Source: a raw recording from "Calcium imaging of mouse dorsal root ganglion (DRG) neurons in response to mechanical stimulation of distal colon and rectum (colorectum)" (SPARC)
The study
The authors remove mouse colorectum with its spinal nerves and dorsal root ganglia (DRGs) still attached, keep it in warm Krebs solution, stimulate the colorectum mechanically (distension, mucosal shear) and then chemically, and image the ganglia to find which neurons respond and where they lie.

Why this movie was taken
It is one of many recordings made to survey responses ganglion by ganglion, not chosen for what it shows. T13 DRG, female, 19.5 weeks, zymosan group. VGLUT2 sensory neurons express GCaMP6f (brighter when calcium rises). Widefield. The stimulus, read from the file name, is probably graded distension (15 to 60 mmHg); onset times are not recorded. Only a small share of a ganglion's neurons serve the colon. Top: fluorescence as deposited, reduced in size. Bottom: same field, aligned, showing each spot's rise over baseline relative to its surroundings (black none, white 4%), lightly smoothed; it hides whole-field changes, and focus shifts, movement or debris can light it up. Rings or crescents during shifts are probably dust. 175 frames, one in 12 of 2100, over about 35 s (timed from this mouse's other recordings); brief events can be missed. Scale unknown.

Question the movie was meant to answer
Do any neurons in this ganglion change calcium during the recording, and if so which, when and how?

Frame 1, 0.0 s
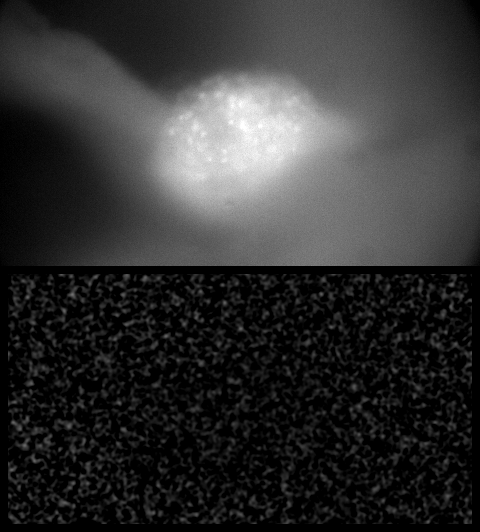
The ganglion here is a T13 dorsal root ganglion, a swelling packed with sensory cell bodies that tapers at both ends into root and spinal nerve. Each neuron is pseudounipolar: one branch of its axon runs to the periphery, the other to the spinal cord. At thoracolumbar levels, colonic afferents are known to arrive mainly through the splanchnic nerves, and they are greatly outnumbered by neurons serving skin, muscle and other viscera.

Distension should stretch afferent endings in the gut wall, open mechanosensitive channels and fire spikes. Spikes that travel back and invade the soma open voltage-gated calcium channels, and GCaMP6f reports the calcium entry. The graded pressures probably separate low- from high-threshold afferents. Zymosan, an inflammatory yeast extract, sensitizes colonic afferents in other work, so responses in this animal could be enhanced.

At this moment the neurons appear to be at rest. Dozens of somata stand out within the ganglion's diffuse glow, but that brightness mixes indicator expression, depth and resting calcium, so it does not mean they are firing. The change map holds only faint speckle, the same over ganglion and surroundings, with no soma-sized rise.

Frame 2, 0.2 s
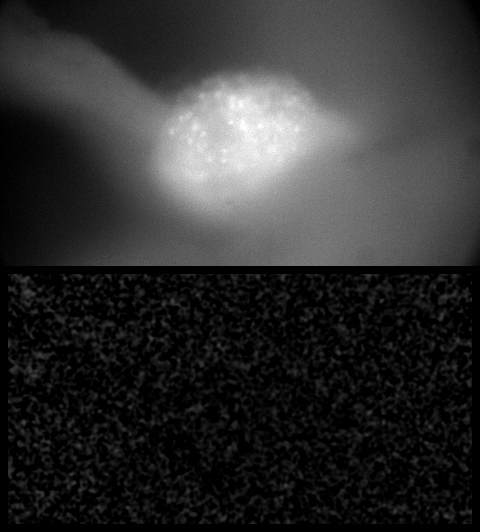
The neurons remain at rest: over these 0.2 s no cell body gains calcium above the noise. The same somata stand out in the ganglion, and the change map still shows only fine speckle, slightly fainter than before and no stronger over the ganglion than over the surrounding tissue.

The interval is long enough to catch the start of a response, because GCaMP6f in other neurons rises within tens to hundreds of milliseconds of a spike burst. A soma invaded by a train of spikes should therefore have begun to brighten as a compact, cell-sized spot. Single spikes could still go unseen, since widefield light from out-of-focus neighbours dilutes a small rise. Silence without a stimulus would be expected, as most DRG neurons fire little spontaneously in other preparations, so this quiet probably represents baseline, though the distension onset is unknown.

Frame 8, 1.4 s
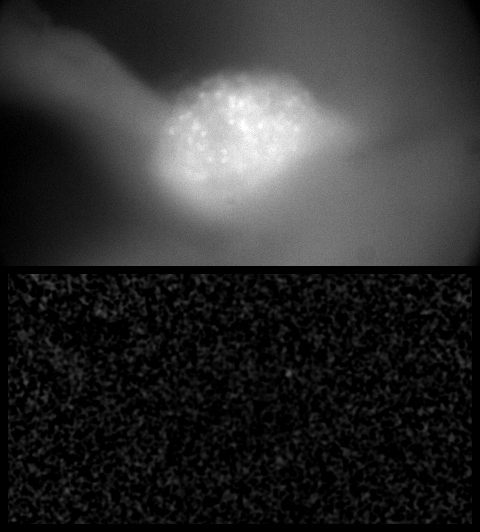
One neuron may be starting to take up calcium, although the rest of the ganglion stays quiet. Through 1.2 s no soma rises above the speckle. At 1.4 s a single compact, roughly soma-sized spot appears within the ganglion, in the half away from the broad nerve trunk and close to the edge where somata are visible. It stands slightly above the speckle but reaches only a small part of the 4% scale, and no matching brightening is evident in the raw fluorescence.

If real, this would fit a few spikes invading one cell body and opening its calcium channels, with neighbours unaffected because each soma is driven by its own axon. A lone cell could be a colonic afferent or a spontaneously active neuron. One frame cannot exclude noise: a GCaMP6f transient should persist or grow over the next few hundred milliseconds, whereas noise should vanish.

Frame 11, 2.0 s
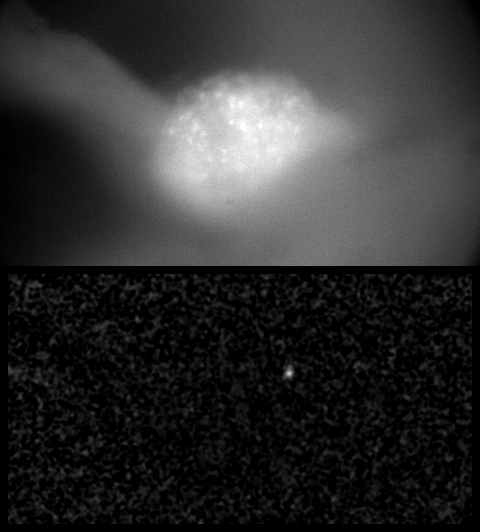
The candidate neuron is genuinely taking up calcium: its spot stays in place, strengthens clearly by 1.6 s and crests at about 1.8 s, with a similar level at 2.0 s. Noise would not have grown in one place like this, and movement or a focus change should have lit the edges of many somata, yet no other cell rises above the speckle.

The rise builds over about 0.4 to 0.6 s to roughly 5% above the cell's surroundings. After a single spike GCaMP6f peaks in under 0.2 s (PMC6709205), so the soma is probably being invaded by several spikes in succession, with calcium entering through voltage-gated channels faster than pumps and buffers remove it. By 2.0 s entry no longer exceeds removal. The silence of its neighbours fits one afferent driven through its own axon. A low-threshold colonic afferent is possible, but without a stimulus time, spontaneous firing remains equally open.

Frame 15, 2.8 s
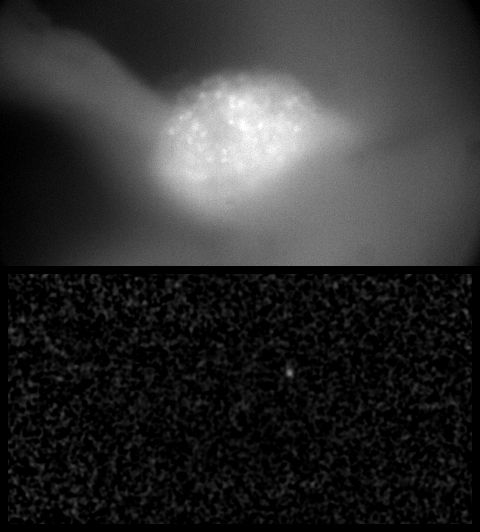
The active neuron has passed its calcium peak and is clearing the load, but not smoothly. Its spot fades quickly through 2.2 and 2.4 s, then the fall stops, and at 2.6 to 2.8 s it holds at well over half its peak. The crest near 1.8 to 2.0 s was therefore a transient, not the start of a lasting balance between entry and removal.

Firing probably stopped or dropped sharply, letting membrane pumps, exchangers, ER and mitochondria outpace calcium entry, and then a few further spikes topped the soma up. Simple slow clearance from a large soma should give a steady decline rather than a shoulder, although noise makes so small a shoulder uncertain. A brief burst with a weak tail argues mildly against a slowly adapting afferent under steady distension; a rapidly adapting ending or spontaneous discharge would fit better. No other neuron joins in, so there is no sign of a shared drive.

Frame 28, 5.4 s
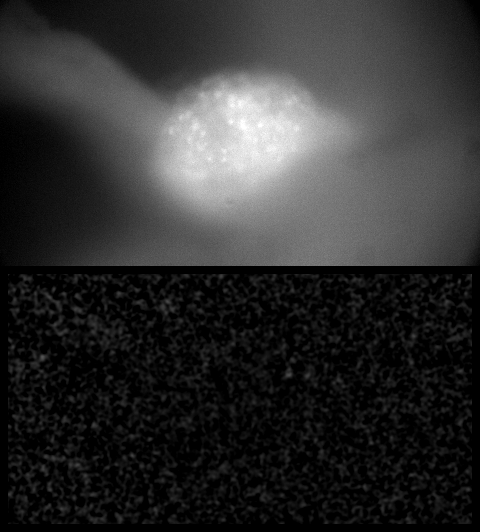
The active neuron finishes clearing its calcium: it holds a shoulder until about 3.0 to 3.2 s, then drops into the speckle by 3.6 to 3.8 s and stays undetectable through 4.6 s. The detectable transient therefore lasted a little over 2 s. The quick final fall supports a few late spikes having held the shoulder up, since the same soma cleared promptly once it began to fall.

At 5.0 to 5.2 s the same soma gains calcium again, by about 2%, as a compact spot that has already faded by 5.4 s. This small transient is probably one or a few spikes. The ganglion jerks very slightly at about 5.4 s, when a speck beside the cell and a diffuse patch over the nerve trunk also appear, but the soma had brightened before that, so movement does not explain its rise. A brief speck at 5.0 s falls outside the ganglion and is not a neuronal response. No other soma shows a convincing rise, so activity remains confined to one cell, and spontaneous or stimulus-driven firing cannot be separated.

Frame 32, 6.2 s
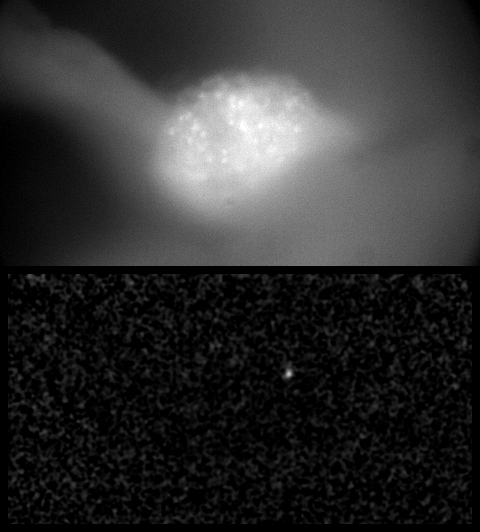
The same neuron is loading calcium once more, and much more strongly than in its small transient at 5.0 s. That transient has nearly cleared at 5.4 to 5.6 s; the spot firms up at 5.8 s, then climbs steeply through 6.0 and 6.2 s, when its core reaches much of the 4% scale. The diffuse patch over the nerve trunk fades as the soma brightens, so tissue movement does not explain this rise.

The cell is probably being invaded by a new spike train, since each spike adds calcium before the last load is cleared. This repeat, about 4 s after the first peak, makes a single isolated discharge less likely. It starts within about half a second of the slight jerk of the ganglion at 5.4 s, so a mechanical event at the gut, such as a contraction or a change in pressure, could have driven it, but that is a guess. Irregular or bursting ongoing activity, possibly raised by zymosan, could equally produce it. No other soma joins in, so no population response is evident.

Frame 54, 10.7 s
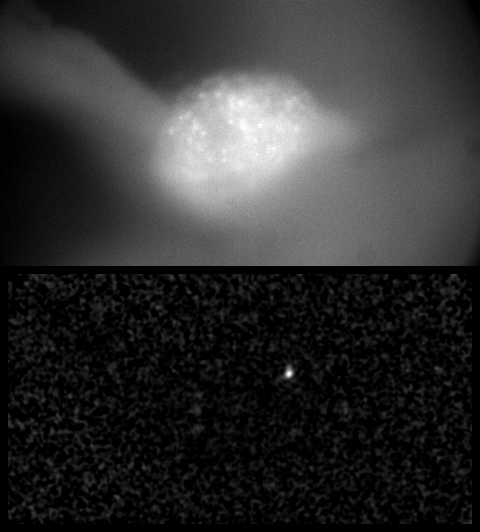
The active neuron now holds a sustained calcium load instead of repeating its brief transient. Its spot stays well above the speckle in every sampled frame for 4.5 s, is strongest near 9.9 s and is still brighter at 10.7 s than at 6.2 s. Its first load faded from view within about 2 s of its peak, so continued spiking is probably replacing calcium as fast as it is cleared. My earlier leaning toward a rapidly adapting ending is therefore weakened: a slowly adapting afferent under maintained distension fits too, as does prolonged spontaneous discharge.

Two neighbouring neurons in the ganglion's nerve-trunk half also load calcium. The one nearer the soma-rich edge gains about 2% at 8.0 s, clears within a second, then gains about 3% at 9.7 s; the other rises to about 3% by 10.1 s. Both lose more than half by 10.7 s. Each is a filled, soma-sized spot that rises faster than it decays, and the ganglion does not visibly shift, so calcium entry fits better than movement. In similar colorectal recordings one spike raises somatic GCaMP6f by more than 3%, and it clears in 1 to 2 s (PMC6513768), so each transient may be only one or a few spikes. Their near-coincidence at 9.7 to 10.1 s, as the first cell crests, could reflect a shared drive, but one coincidence may be chance.

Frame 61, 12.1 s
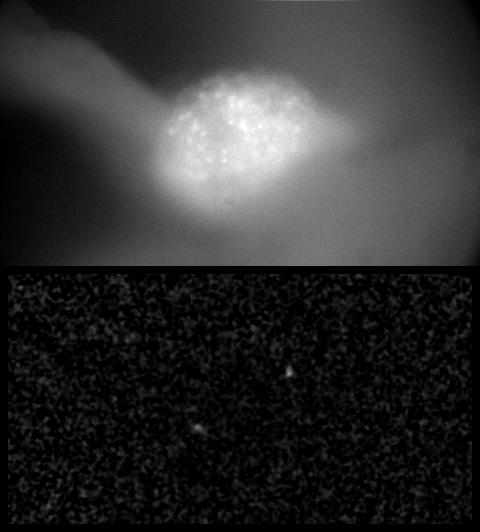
The first neuron is now unloading its sustained calcium, while its neighbour in the nerve-trunk half begins to load again. The first cell's spot weakens steadily from 10.7 s to about half by 12.1 s. Its firing has probably slowed, so clearance again exceeds entry. The larger starting load could explain why it is still clearly visible after 1.4 s, though some residual spiking is also possible.

The second neuron, the one of the two neighbours farther from the soma-rich edge, never quite returns to rest after its transient at 10.1 s. It keeps a low load of about 1% until 11.7 s, probably maintained by occasional spikes, then brightens at 11.9 and 12.1 s as a compact spot. The third neuron, beside it, fades into the speckle and does not join. Two adjacent somata parting company like this shows that each is driven through its own axon, and that the brightening is not a shift of the tissue. The first and second cells changing in opposite directions suggests separate drives or different adaptation rather than one synchronous response.

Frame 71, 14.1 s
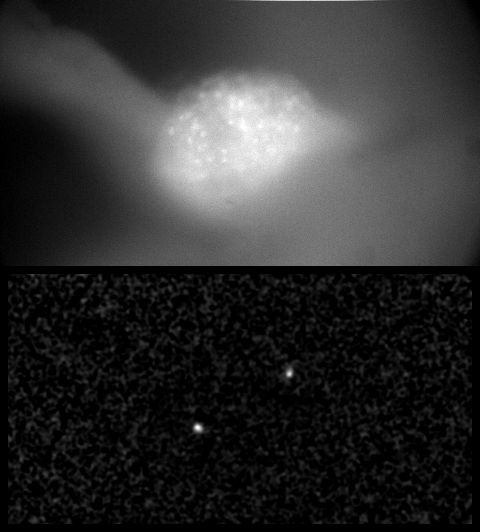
The second neuron is now firing hard enough to load strongly, and the first has resumed loading calcium. The second cell holds a modest, fairly level rise from 12.1 to 13.1 s, steps up sharply by 13.5 s and stays near the top of the 4% scale through 14.1 s. This compact, persistent growth, with no trunk patch or other lit somata, argues against movement. Low-rate firing probably gave way to a faster spike train, which outran clearance.

The first cell stops fading after 12.1 s, recovers through 12.7 s and is brightest around 13.5 to 13.7 s, with perhaps a slight dip by 14.1 s. Its decline was therefore a lull within ongoing activity, not the end of its discharge. The third neuron stays silent.

Both active cells strengthen between 13.1 and 13.5 s, so my reading of separate drives at 12.1 s is weakened. A pressure step or gut contraction could recruit both, but a coincidence between two irregularly firing cells could be chance.

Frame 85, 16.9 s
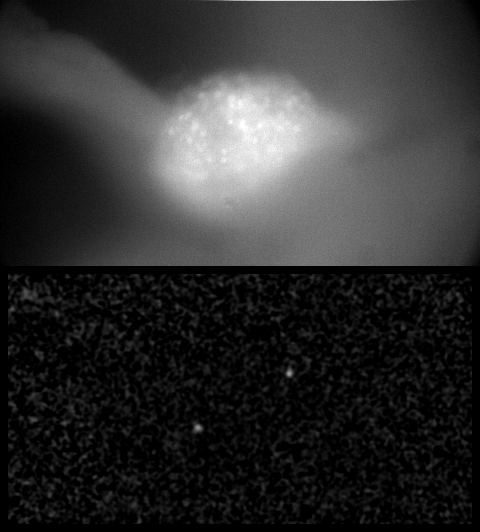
Both active neurons are now unloading calcium, so their firing has probably slowed. They hold their load until about 14.5 s, then diverge: the first cell falls to about half by 15.5 s and lower still by 16.5 s, while the second declines more gradually and is still clear, though much weaker, at 16.9 s. By then the first cell has brightened again over two sampled frames, probably from a few new spikes.

The second cell's slow fall comes in steps, pausing near 15.3 and 16.5 s, and the same cell shed more than half of its small load within about 0.6 s after 10.1 s. A spike train that tapers rather than stops is therefore likelier than slow clearance, although a larger load may also clear more slowly. The display's 4% ceiling hides some of how high it began.

Strengthening together near 13.5 s and starting to fall together after 14.5 s modestly favours a shared drive, such as a gut contraction that passes. The different decays could then be each cell's own adaptation, but chance overlap remains possible. The third neuron stays silent and no new soma responds; the faint patches over the trunk lie outside the ganglion and are not somatic responses.

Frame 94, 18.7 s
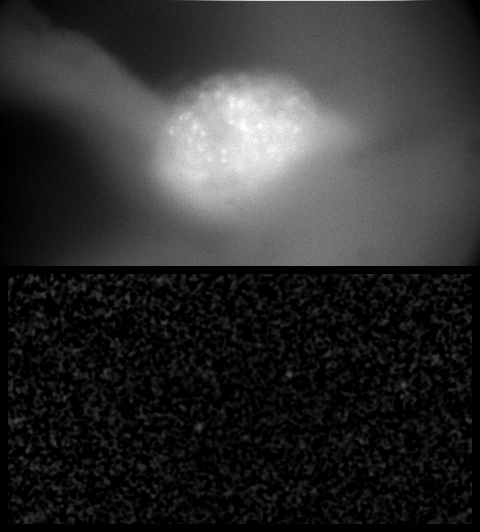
Both active neurons clear most of their remaining calcium, but the first fires once more on the way. Its spot stays up and is slightly stronger around 17.3 to 17.7 s, then drops within about 1 s to barely above the speckle at 18.7 s. The recovery seen at 16.9 s was therefore the start of a small transient, probably from a short spike burst. Its fast fall resembles the end of this cell's first transient, so clearance in this soma seems consistently quick once spiking stops.

The second neuron does not join that burst: its spot keeps fading, pausing briefly near 17.4 s, and is also close to noise by 18.7 s, over 4 s after its decline began. Since this cell cleared a smaller load within a second earlier, a tapering spike train explains the long decline better than sluggish clearance, though a larger load could slow it. One cell reloading while the other only unloads weakens the case for a shared drive, although different thresholds remain possible. No other soma responds; a faint speck at 18.7 s lies outside the ganglion.

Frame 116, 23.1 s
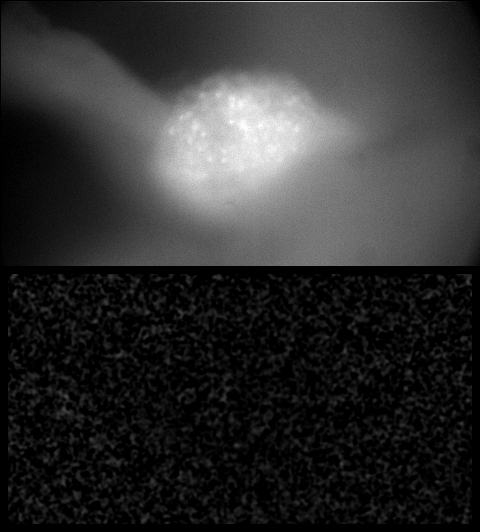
The second neuron finishes clearing its calcium and falls silent, while the first fires weakly once more before it too goes quiet. The second cell's spot is lost in the speckle by 19.5 s. The first is only a trace at 19.5 s, then regains about 2% at 20.9 to 21.5 s as a compact spot at the same soma, and fades again by about 21.7 to 22.5 s. That size suits one or a few spikes. By 23.1 s pumps and exchangers have brought both somata back to about their level at the start.

The whole field shifts slightly at 19.7 s and stays shifted through 23.1 s. The first cell's rise begins over 1 s later and ends while the shift persists, so the shift alone is unlikely to have caused it. A held displacement like this could be the gut pulling on its nerve as pressure is stepped up; a similar preparation held each distension for 5 s (PMC6513768). If so, these neurons answered that step with at most one small transient. Adaptation after their earlier discharge, or firing that never depended on distension, could explain this. No other soma responds; the faint mottling at 23.1 s lies over the trunk, outside the ganglion.

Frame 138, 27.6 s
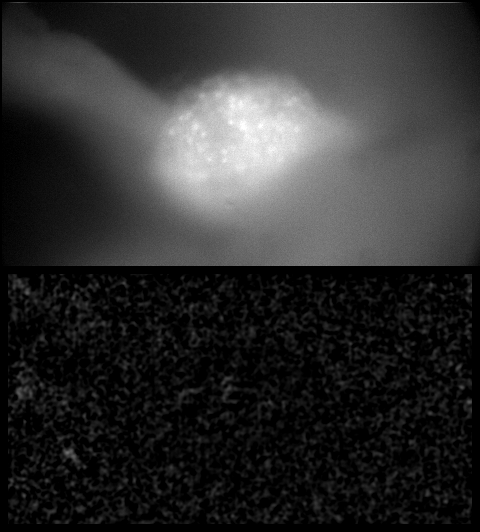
The active neurons stay silent for another 4.5 s, so their earlier discharge has not resumed and their calcium appears to be held at baseline. No compact soma-sized spot rises out of the speckle, and the first cell, the last to fire, has now been quiet for about 6 s.

The silence holds through a change in the mechanics. The field returns to its former place at 24.3 s, after about 4.6 s displaced, and shifts again at 26.1 s. Other distension recordings in this dataset show similar displacements of about 5 s separated by short gaps, so these are probably pressure steps pulling on the nerve, though pressure itself is not recorded. A stimulus that has simply ended is therefore a poor explanation for the quiet. Adaptation, or firing unrelated to distension, fits better.

Faint curved streaks appear among the bright somata in the nerve-trunk half soon after the second shift and persist at 27.6 s. They are open arcs, not filled cell bodies, and the same arcs lie in the same places in a recording of this ganglion at another focal depth, so they are dust unmasked by the shift, not calcium entry.

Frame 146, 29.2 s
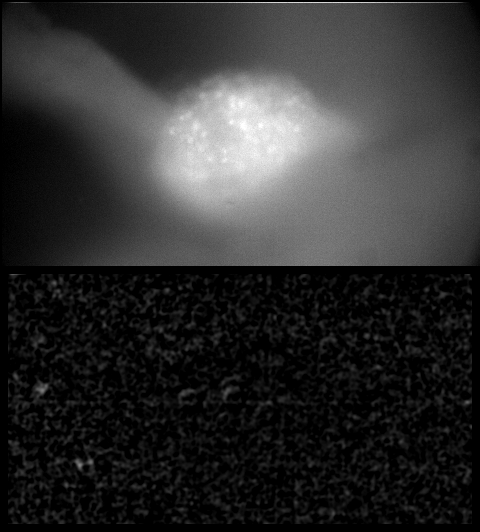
The active neurons stay silent for another 1.6 s, so calcium in their somata is probably still held near baseline and the pause now exceeds 7 s. No filled, soma-sized spot appears at any of the responding cells or elsewhere in the ganglion. The displacement that began at 26.1 s is still in place, so the quiet now covers about 3 s of what is probably a second strong pull by the gut. Sustained activation of these cells by that pull can be ruled out at this sensitivity, although isolated spikes could be missed.

The curved streaks within the ganglion persist as open crescents and never fill in as a calcium-loaded soma would, which fits dust shifted against the tissue.

Two compact spots brighten outside the ganglion, beside the trunk, and one changes position and shape from 28.2 to 29.2 s. Drifting debris fits better than cells, so I count no new responder.

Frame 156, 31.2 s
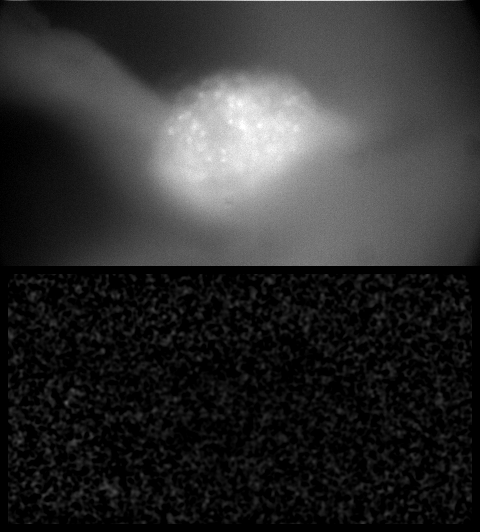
The active neurons remain silent for another 2 s, so their somata are probably still holding calcium near baseline, and the pause now exceeds 9 s. No filled, soma-sized rise appears at any responding cell or elsewhere in the ganglion. The field slips back toward its former place at about 31.0 s, ending a displacement of about 5 s. If that was a pressure step, these neurons fired detectably neither during it nor at its release, which counts against a simple stretch response at this stage of the recording.

The spot beside the trunk sharpens and brightens through 30.2 to 30.8 s, looking briefly like a responding cell, but it is almost gone by 31.2 s. The crescents within the ganglion vanish in the same 0.4 s, as the field moves back. Calcium in the first neuron's soma took over 1 s to clear, and unrelated cells would not clear together, so this abrupt joint loss supports debris and displaced dust.

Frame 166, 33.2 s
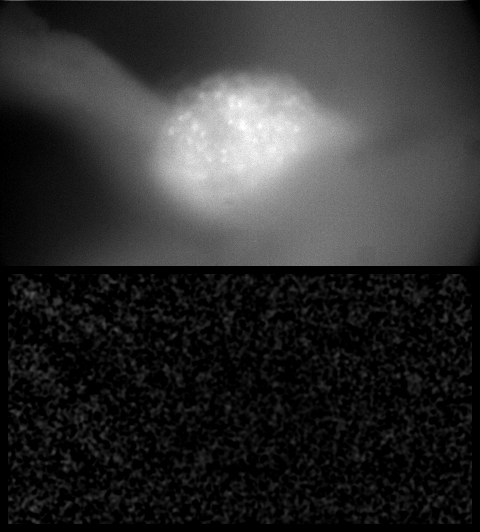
The active neurons stay silent for another 2 s, so the pause now exceeds 11 s and calcium in their somata is probably still near baseline. No compact, filled spot appears at any responding cell or anywhere else in the ganglion. The somata stay as sharp as before, so a sustained response is unlikely to be hidden, although isolated spikes could still be missed.

The silence has now lasted longer than the first cell's sustained load. Because it spans a probable pressure step and its release, adaptation or loss of drive at the nerve endings explains it better than a simple lack of stimulus, but slow irregular spontaneous firing could still pause this long. Without a pressure record, none of these cells can be called a colonic afferent.

Specks beside the trunk, one briefly bright at 32.0 s, change place between 31.6 and 32.8 s and then disappear. Calcium in a fixed soma would not wander, so drifting debris fits better. The faint mottling over the trunk at 33.2 s is not a somatic response either.

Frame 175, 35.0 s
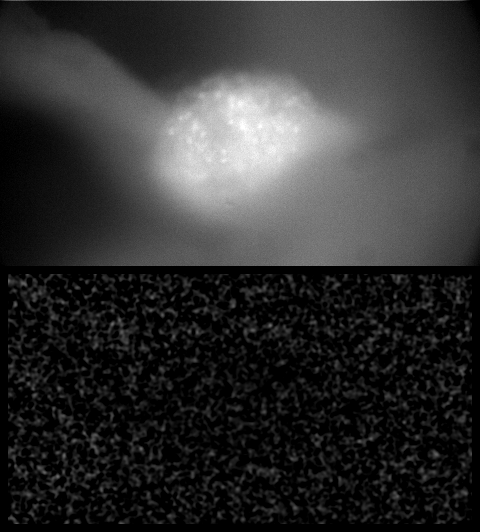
The active neurons stay silent to the end of the recording, so the pause exceeds 13 s and calcium in their somata is probably still near baseline. No compact spot rises at any responding cell or elsewhere in the ganglion. The speckle strengthens at 35.0 s, but it does so inside and outside the ganglion alike, as in the first frame, which fits noise at the end of the record rather than calcium entry.

Three of the dozens of visible somata therefore responded detectably: the first in repeated transients and one sustained load between about 1.4 and 21.5 s, the second from about 9.7 to 19 s, strongest near 14 s, and a third in two brief transients at about 8.0 and 9.7 s. Such sparse activity is what a few visceral afferents among many unrelated neurons would produce. The lasting joint silence includes two held displacements that were probably pressure steps, so it favours adaptation or activity unrelated to distension over a stimulus that merely ended. Matching these episodes to the pressure record would be needed to call any of the cells a colonic afferent.

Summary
Sensory neurons in this T13 ganglion carry signals from peripheral endings toward the spinal cord. Spikes that invade a soma open voltage-gated calcium channels, and GCaMP6f reports the resulting load until pumps, exchangers and buffers remove it. In this movie three somata loaded and cleared calcium while dozens of visible neighbours showed no convincing rise.

The first neuron, in the half away from the nerve trunk, began loading at about 1.4 s, peaked near 1.8 s at roughly 5%, paused in its fall and was back near the noise by 3.8 s. A small transient followed at 5.0 s. It loaded again from about 5.8 s and held calcium up, with a lull near 12.1 s, until about 14.5 s. Smaller transients came around 17 to 17.7 s and 21 s. The second neuron, in the trunk half, had a brief transient at 9.7 to 10.5 s, rose again from 11.9 s, was strong from 13.5 to 14.5 s and faded by 19.5 s. A third, beside the second, had two short transients at 8.0 and 9.7 s. None was detectable from about 22 s to the end. Spike trains of varying rate probably drove these loads; spikes were not recorded.

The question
Yes: three neurons changed calcium. The first did so repeatedly between about 1.4 and 21.5 s, the second from 9.7 to 19 s, mainly in one long episode, and the third only briefly at 8.0 and 9.7 s. The frame at 2.0 s shows the first neuron alone, 9.9 s all three, 14.1 s the first and second, and 23.1 to 35.0 s none. Compact, fixed, soma-sized spots that rise faster than they decay support real responses. The late crescents are dust, since they lie in the same places in a recording at another focal depth, and the wandering spots were probably debris.

The movie answers which and when clearly, but how only partly. All three somata were silent in a mucosal-shear recording of the same layer, and a soma at the first neuron's position also fired in another distension recording. Distension is therefore a reasonable drive, but pressure is not recorded, spontaneous firing is not excluded, and weak or brief responses may be missed.

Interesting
1. The neurons fell quiet just when the gut was probably being stretched hardest. The field was displaced from 19.7 to 24.3 s and from 26.1 to 31.0 s, and an L2 distension recording shows displacements at almost the same times as the last two of four growing steps. Only one small transient, at 21 s, falls within them here. In a similar preparation both low- and high-threshold muscular afferents responded to the stronger steps (PMC6513768), so these cells may have adapted, been driven by contractions, or fired independently of pressure. I am confident of the silence, less so that the shifts are pressure steps. A pressure trace, and the steps given in reverse order, would test it.

2. Activity coincided twice: the second and third neurons fired together near 9.7 to 10 s as the first crested, and the first and second strengthened together at 13.1 to 13.5 s. The L2 recording's second displacement starts at 13.1 s, so a pressure step is possible for the later one. My confidence is low, because the first cell was active from 1.4 s, before any step would be expected, and burst alone near 17.5 s. Repeated trials and gut-motion recording would help.

3. The second neuron's large load took 4 to 5 s to clear, whereas the first cell repeatedly cleared within 1 to 2 s. The second cell's own brief transient lost more than half within about 0.6 s, and its long decline fell in steps, so tapering firing is likelier than slow clearance. The 4% ceiling hides some of the peak. Stimulating the nerve with identical spike trains and comparing decays would settle it.

